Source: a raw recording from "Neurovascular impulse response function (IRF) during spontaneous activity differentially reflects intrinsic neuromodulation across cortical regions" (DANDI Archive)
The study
The authors image spontaneous activity across the dorsal cortex of awake, head-fixed mice and ask whether the coupling between neuronal activity and haemodynamics depends on neuromodulation. Pupil, whisking and body movement track arousal.

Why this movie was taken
It is one of the control recordings with a mutant GRAB-NE sensor designed not to respond to norepinephrine, in a female C57BL/6 mouse; no stimulus. Widefield view through windows over both hemispheres, anterior up; single cells are not resolved. Left: mutant GRAB-NE fluorescence, corrected for haemoglobin absorption (vessel artefacts can remain), -3 to +3% dF/F. Right: total haemoglobin (blood volume, from reflectance; dilating vessels brighten), -2.9 to +3.6 µM. Both show the same field as change from each pixel's clip median; brighter is more. Black is outside the exposed cortex. Red calcium (jRGECO1a) is listed but not shown. The excerpt is 54 s of a 6000-frame, 10 Hz recording: 181 frames 0.3 s apart, every second one interpolated; smoothed, motion and bleaching not corrected by the movie's makers. Scale not recorded; the picture may be rotated or mirrored. Pupil stays between 61 and 70% of eye diameter, smallest at about 26-34 s. The excerpt was not chosen for content and may be uneventful.

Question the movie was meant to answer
What, if anything, changes in the mutant sensor signal at rest, and how does it relate to blood volume and arousal?

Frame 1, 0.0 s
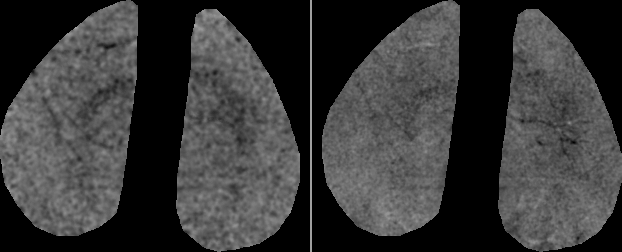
The dorsal cortex of an awake, resting mouse begins slightly below its clip-median state, with blood volume lowest in its central parts. Both hemispheres are exposed, each holding neurons, astrocytes and the pial arteries and veins that feed and drain them. Normally, locus coeruleus axons release norepinephrine across this sheet as arousal rises; it modulates neurons and astrocytes and can constrict vessels, while local neuronal activity tends to dilate arterioles. Here the GRAB-NE sensor is mutated so that it should not respond to norepinephrine, so any change it reports more likely comes from blood absorption left after correction, tissue autofluorescence, or movement.

Total haemoglobin is lowest along a branching pial vessel in one hemisphere that runs transversely and joins the midline, as a vein draining to the sagittal sinus would. It probably holds less blood than its median, although bright spots beside the dark branches could also mean a slight shift of the brain. The mutant sensor is about 0.7% below its median overall and dimmest in a central-to-medial band in both hemispheres, with thin vessel-like lines; this band partly overlaps the low-volume tissue. That overlap suggests a haemodynamic contribution, but one frame cannot separate it from a fixed pattern or slow drift. The test is whether the two signals later move together, and whether either follows the pupil.

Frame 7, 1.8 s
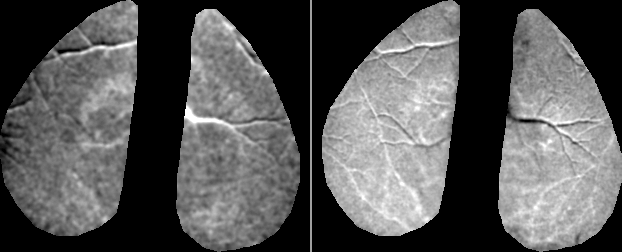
The brain probably shifts slightly under the windows as the mouse moves, and cortical blood volume then rises. Between 0.6 and 1.2 s, pial vessels in both hemispheres abruptly gain paired bright and dark edges in total haemoglobin, the sign of displacement rather than simultaneous dilation and constriction; the accelerometer is above its resting median in these seconds. By 1.8 s the surrounding tissue has brightened too, most clearly posteriorly, where branching vessels fill in. This slower rise suggests real arteriolar dilation and added blood, perhaps driven by neuronal activity accompanying movement.

The mutant sensor brightens across both hemispheres at about 1.2 s, then dims over much of the cortex as blood volume climbs, leaving one large vessel bright where haemoglobin reads dark. Because this sensor should not bind norepinephrine, movement, metabolic autofluorescence or imperfect blood correction are likelier sources. The medial band that began dim is now relatively bright, which argues against a fixed pattern. The transverse vein's trunk darkens more broadly than its paired edges require, so it may also lose blood, as large draining veins do at the onset of locomotion in other mice (PMC11931294).

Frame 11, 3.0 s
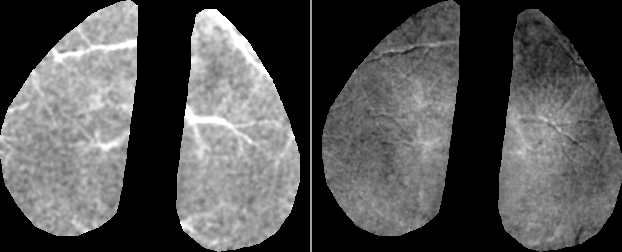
The cortex now loses the blood it gained a second earlier: total haemoglobin falls across most of both hemispheres, deepest in the anterior part of one and in lateral tissue of the other, while medial and central territories stay fuller. Posterior pial vessels that had filled fade into the tissue, so arterioles are probably regaining tone as blood drains. Paired vessel edges weaken by 3.0 s, consistent with the brain settling back toward its earlier position.

The mutant sensor moves the opposite way, brightening across both hemispheres and most along large vessels. With a sensor that should not bind norepinephrine, the simplest source is undercorrected absorption: less blood lets more fluorescence escape. That is incomplete. The gain is large in lateral and anterior tissue, above 1%, but small or absent along the posterior vessel tree although blood falls there strongly, so the sign or size of the error differs between regions. One anterior vessel is bright in both signals, suggesting local correction error or displacement, and a metabolic flavin contribution remains possible. The early medial arc is clear at 2.4 s, then largely merges with brighter surrounding tissue.

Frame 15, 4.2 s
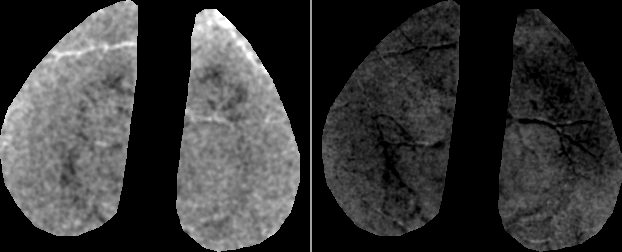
The cortex goes on losing blood and drops below its median, probably because pial arteries constrict after the earlier dilation and their draining veins then empty. Medial tissue holds its blood until about 3.6 s, then total haemoglobin falls steeply in both hemispheres. In one, a branching posterior tree darkens and broadens after 3.0 s; in the other, the transverse vein and its lateral branches do the same. That vein is widest at the midline, where it would meet the sagittal sinus, so its darkening reports venous blood lost rather than arterial constriction. This gradual, mostly one-signed change fits loss of blood better than displacement, though a bright edge on the vein leaves some shift possible. The mouse's own norepinephrine could contribute, but this sensor cannot show it.

The mutant sensor's vessel brightness fades sharply between 3.0 and 3.6 s. By 4.2 s it has dim patches around the dark tree and in the other hemisphere's blood-poor anteromedial tissue. Simple undercorrection would brighten these regions, weakening my previous explanation; local overcorrection or metabolic autofluorescence may contribute.

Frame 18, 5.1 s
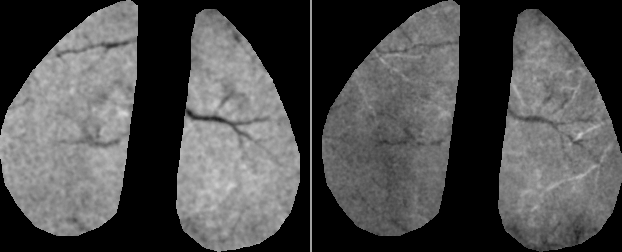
The cortex starts to refill with blood, probably as pial arterioles relax. Until 4.8 s the transverse veins and their branches are still very poor in total haemoglobin; then tissue brightens across both hemispheres, less in the posterior-central part of one. Thin vessels entering from the lateral side brighten along their length, as expected of dilating middle cerebral artery branches, while the transverse vein is still dark. This is the order expected when arteries refill first. The state at 5.1 s is interpolated halfway to the next sample, so the speed of this rise is unresolved.

The mutant sensor's large veins flip from bright to dark, already beginning at 4.8 s in one hemisphere, while its dim tissue patches largely fade. Sensor and haemoglobin are both low over the same veins at 5.1 s, whereas at 4.2 s they were opposed, but the interpolated state may blend emptied veins with refilled ones. It is therefore weak evidence against undercorrection; only the slight dimming over one blood-poor vein at 4.8 s points to movement or a variable correction error.

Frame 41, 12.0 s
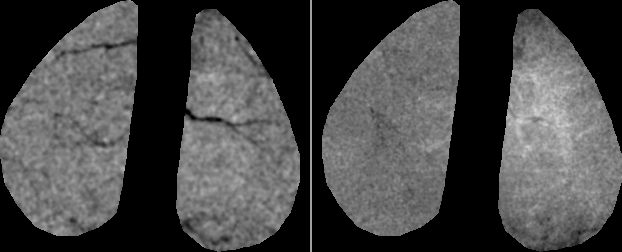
The cortex swings repeatedly between filled and blood-poor states, probably as pial arteries relax and regain tone. Total haemoglobin surges by 5.4 s, when lateral branches are bright; by 7.2-8.4 s posterior branches have darkened with the surrounding tissue, while medial cortex keeps more blood. Medial tissue and nearby vessels refill strongly at 9.6 s, blood falls again by 10.8 s, and at 12.0 s one hemisphere is fuller. The two refills are about 4 s apart, at the fast edge of the 0.05-0.25 Hz vasomotion band used in awake mice (PMC12361817), so breathing or heartbeat sampled too slowly may contribute. Paired vessel edges return at about 7.2 s, when whisking is strong and the accelerometer is well above its median, so the mouse's movement is probably shifting the brain.

The mutant sensor's medial arc brightens at about 6.6 s and again at 9.6 s, when total haemoglobin shows a similar arc, and its dim patch at 8.4 s overlies the blood-poor tree. This in-phase tissue pattern favours overcorrected absorption, though metabolic autofluorescence remains possible. Veins behave differently: they are dark at 5.4, 9.6 and 12.0 s, when full or refilling, and bright between, closer to undercorrection. One uniform correction error therefore cannot explain both.

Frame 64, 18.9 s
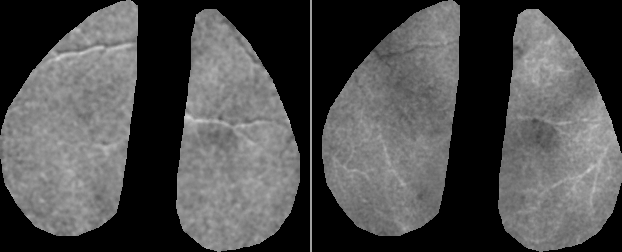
The cortex loses blood and then refills unevenly, probably because arterioles regain and release tone in different territories at different times. Total haemoglobin fades from the fuller hemisphere by 13.2 s and is low in both by 14.4 s, when the lateral branching tree stands out dark. Posterior and lateral branches then brighten, unsteadily, from 16.2 to 18.9 s, consistent with dilating arteries, while a central-to-medial patch beside the transverse vein stays blood-poor. That patch lasts over 3 s and has a counterpart in the other hemisphere, so it probably reflects regional vascular control, perhaps following coordinated neuronal activity, beneath the faster fluctuations noted earlier. The mouse is still here, with body movement at its median for most of this stretch and whisking low, and cortex-wide blood swings are small, within about 0.7 µM of the median.

The mutant sensor dims over roughly the same patches from 14.4-15.6 s and keeps a small one at 18.9 s. This supports overcorrected absorption or metabolic autofluorescence, although the filling arteries gain no matching brightness. Its veins turn from dark to bright with paired edges, favouring displacement; interpolation blurs the timing. The pupil has narrowed from about 70 to 65% of eye diameter, and the sensor is on average dimmer than in the first seconds, but one step cannot show coupling.

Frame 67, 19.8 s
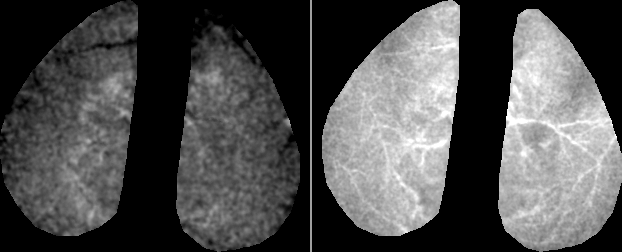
Both hemispheres fill with blood within a second, probably as arterioles dilate together and their veins then distend, with a rise in venous pressure as a possible addition. Total haemoglobin changes little over most of the cortex until 19.2 s, then climbs steeply by 19.8 s, but posterolateral artery-like branches in one hemisphere are already bright at 19.2 s, ahead of the transverse vein. The state between is interpolated, so the onset is blurred. By 19.8 s the transverse veins are brightest toward the midline, alongside posterior and lateral branches and the tissue. Movement alone is an unconvincing cause, because the accelerometer rises only slightly above its median in these seconds. The blood-poor patch survives beside one vein, while its counterpart largely fills.

The mutant sensor falls across both hemispheres to its lowest value so far, about 1.1% below its median and deepest anteriorly, and its anterior vein turns dark. This opposes the blood rise, so my overcorrection explanation cannot hold generally; undercorrected absorption fits better. Yet its medial arc, most obvious in one hemisphere, stays near its median where blood gain is strong, so tissue autofluorescence or region-dependent correction error may also contribute. Norepinephrine loss is an unlikely explanation for this mutant's fall.

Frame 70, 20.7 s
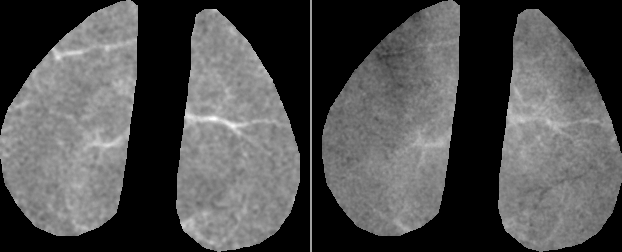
The cortex loses its sudden blood gain within about a second, probably because its arterioles regain tone while blood drains toward the midline sinus, although a passing pressure pulse could add to the fall. Total haemoglobin falls first in the anterior and lateral cortex of one hemisphere, and the fine lateral and posterior branches fade by 20.4 s. The transverse veins and medial tissue stay full longer, then weaken by 20.7 s, when a posterolateral branch in the other hemisphere is dark. Supplying arteries emptying before collecting veins gives this order. Since 20.7 s is interpolated, the last step's speed is uncertain. The blood-poor patch merges with its surroundings, so it is not fixed.

The mutant sensor recovers across both hemispheres as blood falls, again fitting undercorrected absorption in tissue. Its transverse veins brighten while still blood-rich, and its anterior vein flips from dark to bright, so movement or vessel-specific correction error is also needed. The medial arc fades with medial blood volume. Norepinephrine need not be involved.

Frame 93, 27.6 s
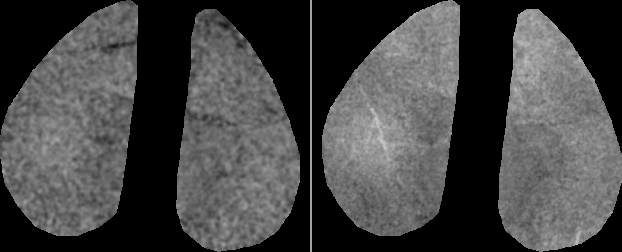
The cortex fills with blood, empties artery-first, then refills focally in one hemisphere. Total haemoglobin rises almost everywhere by 23.1 s, in lateral branches and transverse veins alike. By 24.0 s thin branching vessels, most clearly in one hemisphere, have turned dark while the veins stay bright, so arteries probably regain tone as the veins still drain, supporting the order I proposed earlier. The veins fade by 25.2 s. Lateral tissue in the other hemisphere then brightens at 26.4 s, and a branch crossing it stands out at 27.6 s. This is probably a middle cerebral artery branch dilating to supply locally active neurons, although no calcium signal is shown.

The mutant sensor is also brighter over that lateral patch, which suggests overcorrected absorption or metabolic flavin fluorescence rather than norepinephrine. Its veins go from dark at 23.1 s to bright at 24.0 s while they stay blood-rich, so a fixed correction error fails again. The focal filling overlaps the pupil's smallest period, so it needs no arousal surge, but one coincidence shows no coupling.

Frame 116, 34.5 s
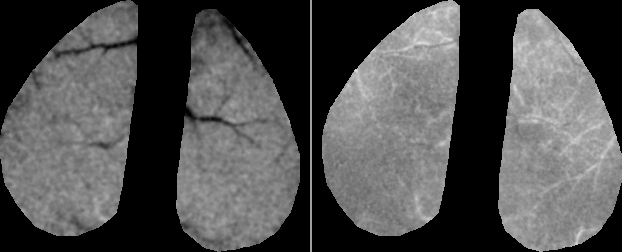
The cortex's mutant sensor sinks for about five seconds while the mouse is at its quietest, probably because brain metabolism or residual blood signals change with arousal. From 28.2 to 33.0 s it sits mostly 0.6-1.0% below its median across both hemispheres, lateral and anterior tissue included, with a brief recovery at 30.6-31.2 s. The pupil is then smallest, whisking is low and body movement is near its median. Total haemoglobin averages near its median, so changing blood volume alone cannot explain this fall. Norepinephrine probably falls too in such calm, but this sensor should not report it.

Beneath it, a central-to-medial territory in each hemisphere repeatedly empties while surrounding cortex refills, probably because its arterioles constrict together as local neuronal activity falls. In one hemisphere total haemoglobin drops beside the midline at 28.8 s and stays relatively low at 30.0 s while the lateral branch remains filled; by 31.2 s both central territories are poor as anterolateral cortex brightens. They darken again by 33.6 s, then begin to refill by 34.5 s as lateral arterial branches fill in the other hemisphere. The sensor dims further in this territory at 28.8 and 33.0 s, a local in-phase signal. By 33.6 s most of the cortex has brightened as blood falls, as undercorrection predicts. Its veins flip from bright to dark by 34.5 s, an interpolated state.

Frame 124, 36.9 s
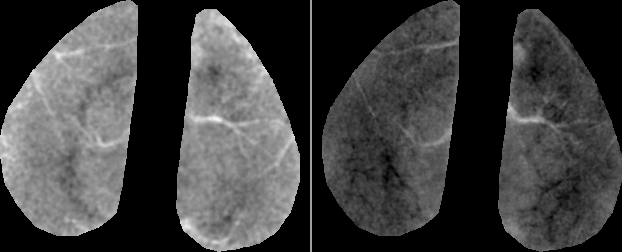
The cortex fills in a brisk surge, then empties arteries first, probably because arterioles dilate together as arousal returns, with a pressure pulse as a possible addition. By 34.8 s total haemoglobin jumps by more than 2 µM across both hemispheres and along the lateral branches. By 35.4 s the transverse veins are widest while a posterolateral branch already stands out less from the tissue. By 36.6 s branching posterior vessels are dark, but the veins remain filled, repeating the order seen at 24 s and suggesting arterioles have regained tone. The surge coincides with a burst of whisking and the pupil beginning to widen from its minimum, so arousal could contribute, but a similar surge near 19.8 s did not need that timing.

The mutant sensor dims at 34.8 s, deepest anteriorly, then brightens as blood drains, again fitting undercorrected absorption. Its mean level over these seconds is nevertheless higher than during the calm just before, although blood is no lower on average, so a slower arousal-linked component is plausible. Its medial arc is bright at 35.4 s and dim by 36.9 s, when the posterior blood-poor tree is dim too. That reversal suggests local flavin autofluorescence, which reports mitochondrial activity (PMC3882276), or overcorrection. The veins turn bright while blood-rich, so movement or vessel-specific error persists.

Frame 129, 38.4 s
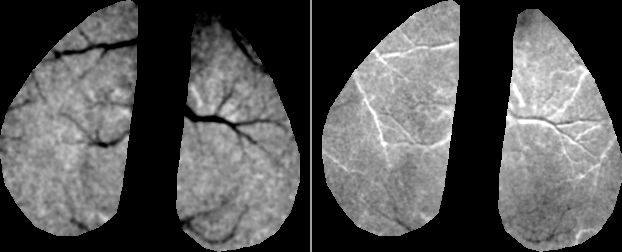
The cortex keeps losing blood until about 37.8 s, then refills within 0.6 s, probably because lateral arteries dilate together, with straining or a breath as a possible addition. The accelerometer stays near its median throughout, so gross body movement is not the evident cause. Total haemoglobin falls lowest along a central-to-medial arc and the posterior trees, and the veins fade last, extending the artery-first emptying. By 38.4 s tissue and lateral, artery-like branches are bright in both hemispheres, while parts of posterior cortex lag. The transverse vein gains adjacent bright and dark edges, so the brain has also shifted slightly, opposite to the shift at 1.2 s, and vessel brightness cannot all be dilation. The intermediate state is interpolated, blurring the onset.

The mutant sensor brightens in most tissue as blood falls, but dims sharply along the same arc, supporting two overlapping sources: undercorrected absorption, and local flavins or overcorrection. During refilling the arc fades and the veins and one frontal pole turn very dark, yet the bright lateral branches have little counterpart. Displacement or vein-specific correction error explains that better than norepinephrine.

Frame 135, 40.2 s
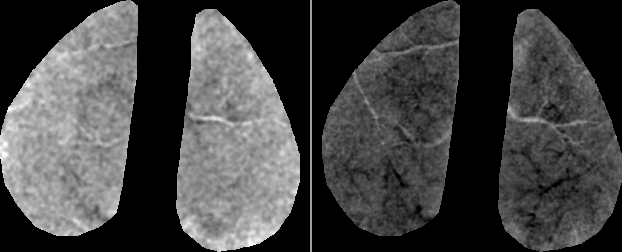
The cortex completes the surge, with blood passing from supplying arteries into veins before the tissue empties. Lateral artery-like branches are already full at 38.4 s; by 39.0 s total haemoglobin peaks in medial tissue and in the transverse veins and their tributaries, which broaden toward the midline. The adjacent dark edges largely vanish by then, so venous filling now outweighs displacement. By 39.6 s posterior branches begin to darken, and by 40.2 s they stand out in blood-poor cortex while the veins stay bright. A posterolateral branch that filled early darkens progressively, consistent with an artery regaining tone, although a falling pressure pulse could contribute.

The mutant sensor dims laterally and anteriorly at the blood peak and recovers as blood drains, again fitting undercorrected absorption. Its medial arc instead brightens with local filling, sparing the less-filled central patch, then fades, favouring flavins or overcorrection. Its veins reverse from dark to bright while blood-rich; uncorrected changes in venous oxygenation may contribute, alongside movement.

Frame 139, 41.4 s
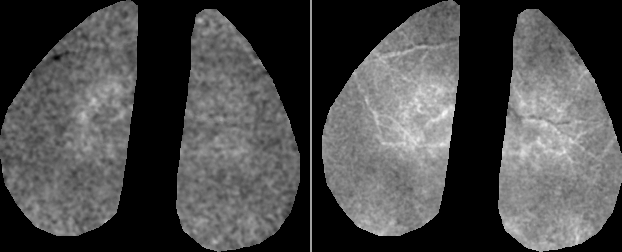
The cortex's transverse veins empty just as its arteries begin the next refill, probably because the preceding arteriolar constriction cut their inflow while they kept draining toward the midline. Total haemoglobin in these veins goes from bright at 40.2 s to very dark at 40.8 s, most broadly near the midline with their tributaries, while tissue and lateral artery-like branches are already brightening. Such one-signed darkening in both hemispheres fits venous emptying better than displacement. By 41.4 s medial tissue, including the often blood-poor central territory, fills strongly and the veins largely recover, though paired edges on one suggest a small shift.

The mutant sensor's veins are brightest when emptiest, as undercorrected absorption predicts, but they were already bright while blood-rich, so oxygenation or another error must contribute. Most tissue then dims as blood rises, whereas the medial arc brightens over the strongest filling in one hemisphere. The other hemisphere's filled medial tissue shows only a weak counterpart, so blood gain alone does not set the arc, leaving flavins or regional overcorrection possible.

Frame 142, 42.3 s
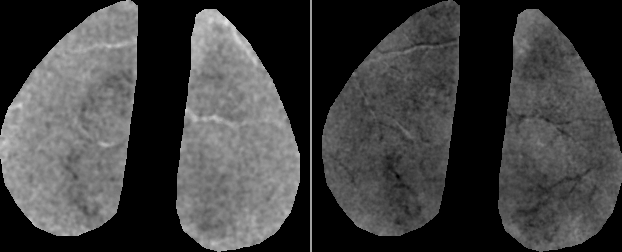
The cortex dumps its refill within about 0.6 s, with posterior territories emptying first, probably because their arterioles regain tone as a pressure pulse passes. Total haemoglobin falls along the posterior branching trees in both hemispheres by 42.0 s, when medial tissue and part of an oblique branch are still relatively full. By 42.3 s medial and anterior tissue has also emptied and the transverse vein is dark, so the artery-before-vein order recurs. The anterior vein has paired edges by then, so some displacement contributes. The state at 42.3 s is probably interpolated, leaving the end of this fall uncertain.

The mutant sensor brightens across both hemispheres as blood drains, again fitting undercorrected absorption. Its veins are already very bright at 42.0 s, before their blood is clearly low, so oxygenation or movement is still needed. Sensor fluorescence stays low along the posterior tree, and the medial arc reverses from bright to dim, again pointing to regional overcorrection or flavins. Norepinephrine binding is not needed to explain either.

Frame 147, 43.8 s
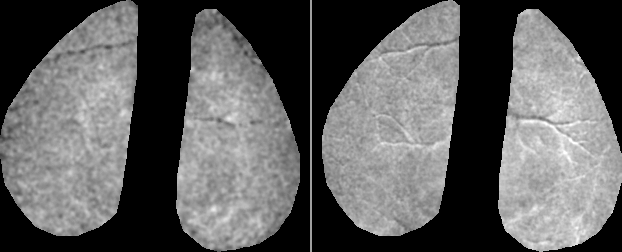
The cortex reaches a trough in blood volume near 42.6 s, then refills from its arteries, probably as arterioles relax and a pressure pulse adds blood. The posterior artery-like branches lose their dark contrast by 43.2 s, while the transverse vein and the central-to-medial territory are still blood-poor. Total haemoglobin then climbs by about 2 µM in both hemispheres by 43.8 s, when these branches are bright; 43.5 s is interpolated, so the speed is unresolved. The transverse vein gains a dark edge beside a bright one, so the brain has also shifted. Surges at about 39.0, 41.4 and 43.8 s are similarly spaced, so breathing aliased by the sparse sampling remains plausible beside vasomotion.

The mutant sensor dims in the medial arc through 43.2 s, matching the blood-poor territory, then brightens there by more than 2% with refilling. This time most other tissue rises slightly with the blood as well, and only the anterior cortex of one hemisphere darkens, so general undercorrection fails for this refill; regional overcorrection or flavins fit better. Its veins vanish at 42.6 s, flare at 43.2 s while blood-poor, then darken, implicating movement or oxygenation.

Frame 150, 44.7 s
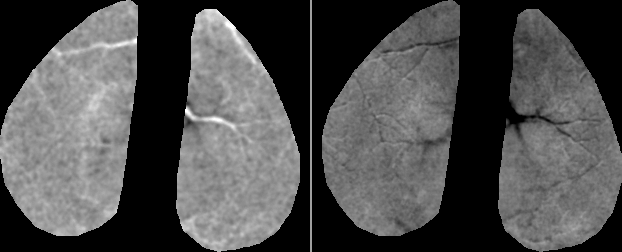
The cortex's medial veins empty ahead of its lateral arteries, probably as the mouse begins its strongest body movement of the clip. In other mice, large veins draining to the sagittal sinus lose haemoglobin early at locomotion onset, before cortical vessels fill (PMC11931294); a fall in midline sinus pressure as a strain or breath ends could also draw blood out. By 44.4 s total haemoglobin is very low in the transverse vein's trunk and tributaries near the midline, although surrounding tissue is still above its median and a posterolateral artery-like branch stays faintly bright; by 44.7 s that branch and the tissue are lower too. Artery-before-vein emptying is therefore not a fixed rule. The broad, one-signed darkening favours lost blood over displacement, although 44.7 s is interpolated, leaving the fall's speed uncertain.

The mutant sensor dims from 43.8 to 44.4 s as blood falls, then brightens, so undercorrected absorption fits only the later step. Its medial arc stays bright in one hemisphere as its blood falls, which weakens simple overcorrection and leaves flavins plausible. The transverse trunks near the midline are dim in the sensor at 44.4 s while blood-poor, and their brightness at 44.7 s is blended with the next sample, so movement or vessel-specific error persists.

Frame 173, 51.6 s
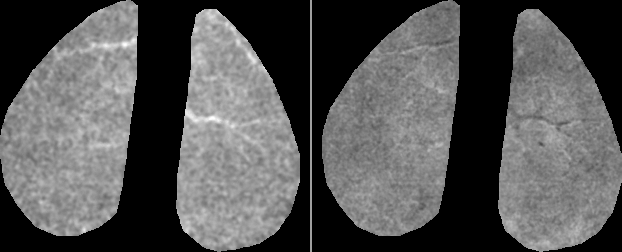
A central-to-medial territory in both hemispheres fills with arterial blood and then empties, probably because movement-related neuronal activity dilates its arterioles and they then regain tone. The filling follows the clip's strongest body movement, at 44-46 s. By 45.6-45.9 s fine branches there brighten in total haemoglobin, most clearly in one hemisphere, while the veins, posterior trees and opposite anterior cortex are dark. These opposite signs favour regional arterial dilation over one uniform pressure pulse. The transverse veins stay dark from 44.4 to about 47.4 s, so emptied draining veins may make room for the incoming arterial blood, as proposed for locomotion in other mice (PMC11931294); venous oxygenation misread as lost volume is another possibility. Tissue blood peaks at 48.0 s, when the veins' dark contrast is gone. By 49.2 s blood is low across both hemispheres; one medial patch is still poor at 50.4 s, and the cortex nears its median by 51.6 s.

The mutant sensor stays about 0.8-1.1% above its median across the cortex from 45.0 to 46.8 s, its longest raised period so far, then falls to 0.7% below it by 49.8 s as the mouse becomes still. GFP also brightens at locomotion onset in other mice (PMC12119086), so this needs no norepinephrine; low blood over much of the cortex may contribute. Its medial arc follows the local filling and emptying, again consistent with flavins or regional overcorrection. Its veins still reverse independently, dark at 50.4 s and bright at 51.6 s, so vessel-specific error remains.

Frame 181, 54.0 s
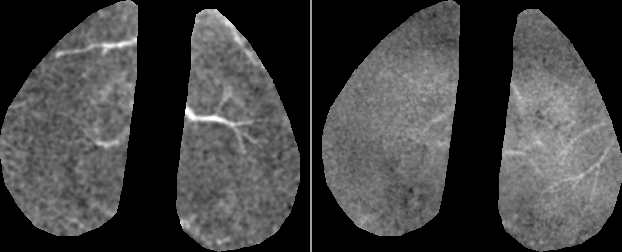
The cortex's arteries fill selectively, probably as arterioles relax together after a brief loss of blood. Total haemoglobin is lowest in tissue and veins at about 52.2 s; a posterolateral branch is brightening by 52.8 s, and by 53.1-53.7 s branches entering laterally and beside the midline are bright in both hemispheres, more strongly in one, then fade by 54.0 s. One transverse vein stays darker than the filled tissue around it while the other fills, so arterial dilation explains this better than a general pressure pulse or displacement. Body movement rises again in these seconds and may drive it. Interpolation blurs the onset.

The mutant sensor dims with the initial blood loss, against undercorrected absorption, and stays dim at 54.0 s as arteries fade. Its medial arc brightens from 53.1 s in both hemispheres, but the filled lateral arteries have no counterpart, leaving flavins or regional error plausible. Over the most contrasted transverse vein it turns from bright to dark to bright, and the last change comes as that vein's blood falls, so undercorrection may explain part of it. Across the clip the non-binding sensor's 2 s average follows pupil size (r about 0.67) whereas blood volume does not, so slow arousal-linked change does reach it. These last seconds are an exception, with a wide pupil and a dim sensor.

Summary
The awake mouse's cortex fills and drains through pial arteries and veins. Arteriolar tone sets inflow, while breathing, straining and movement can shift blood and the brain itself. Total haemoglobin never settles: about two thirds of its cortex-wide variance lies at 0.15-0.35 Hz, with cortex-wide surges near 1.8, 5.4, 9.6, 19.8, 23.4, 27.0, 35, 39.0, 43.8 and 53.4 s. After several surges artery-like branches empty before the transverse veins (20.4, 24.0, 36.6, 40.2 s), but the veins empty first at 44.4 s, as the strongest body movement begins; a central-to-medial territory then fills with arterial blood while the veins stay dark until about 47.4 s. That territory also empties and refills repeatedly, with blood-poor episodes at 28.8, 31.2 and 33.6 s. The mutant sensor fluctuates throughout. Its fast changes oppose blood volume in lateral and anterior tissue and follow it in a medial-to-posterior band. More slowly, it sinks across the cortex from about 28 to 33 s, when the pupil is smallest, and is raised at 45-47 s, during and after movement. Interpolation and possible aliasing limit claims about speed.

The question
Answered in large part. The mutant sensor clearly changes at rest, by about ±1% averaged over the cortex. Its fast relation to blood volume depends on place: opposed in lateral and anterior tissue (r about -0.5 to -0.7), in phase in the medial arc (about +0.6), opposed in the anterior vein and weak or mixed in the transverse veins. Its slow relation is to arousal: averaged over 2 s it follows pupil diameter (r about 0.67), whereas cortex-wide blood volume does not (about -0.16), and removing the mean blood signal leaves this unchanged. Three other mutant-sensor clips, one from this mouse, show the same direction (r 0.46-0.85). These are short clips with few independent arousal changes, and the end of this one breaks the pattern. In other mice GFP also brightens at locomotion onset, and widefield GRAB-NE1m responses resemble GFP's (PMC12119086), so residual absorption, autofluorescence and movement are likelier than norepinephrine. The frames cannot separate these sources or prove that binding is absent.

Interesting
1. A sensor designed not to bind norepinephrine still tracks the pupil. An arousal-linked signal in the working sensor could therefore be partly non-specific. I am fairly confident of the covariation and unsure of its source, which could be flavin metabolism, haemoglobin oxygenation or imperfect correction. Sensor-free and GFP mice, with the calcium channel alongside, would test this.

2. The sign of the sensor's relation to blood is mapped onto the cortex: in phase in a medial-to-posterior band of both hemispheres, opposed at the lateral and anterior margins, with a similar layout in the other mutant clips. Regional over- and undercorrection, or local metabolism, could cause it. I am confident of the map and unsure of the cause. Large veins add errors of their own, turning dark to bright while blood-rich at 39.0-39.6 s. Separate oxy- and deoxyhaemoglobin maps with motion registration would help.

3. The transverse veins darken around the strongest movements (1.2-2.4 and 44.4-47.4 s). Draining veins lose haemoglobin at locomotion onset in other mice (PMC11931294), perhaps making room for arterial blood. My confidence is moderate at 44 s and low at 1.2 s, where displacement contributes. The full 10 Hz data with accelerometer, respiration and vessel diameters would test it.

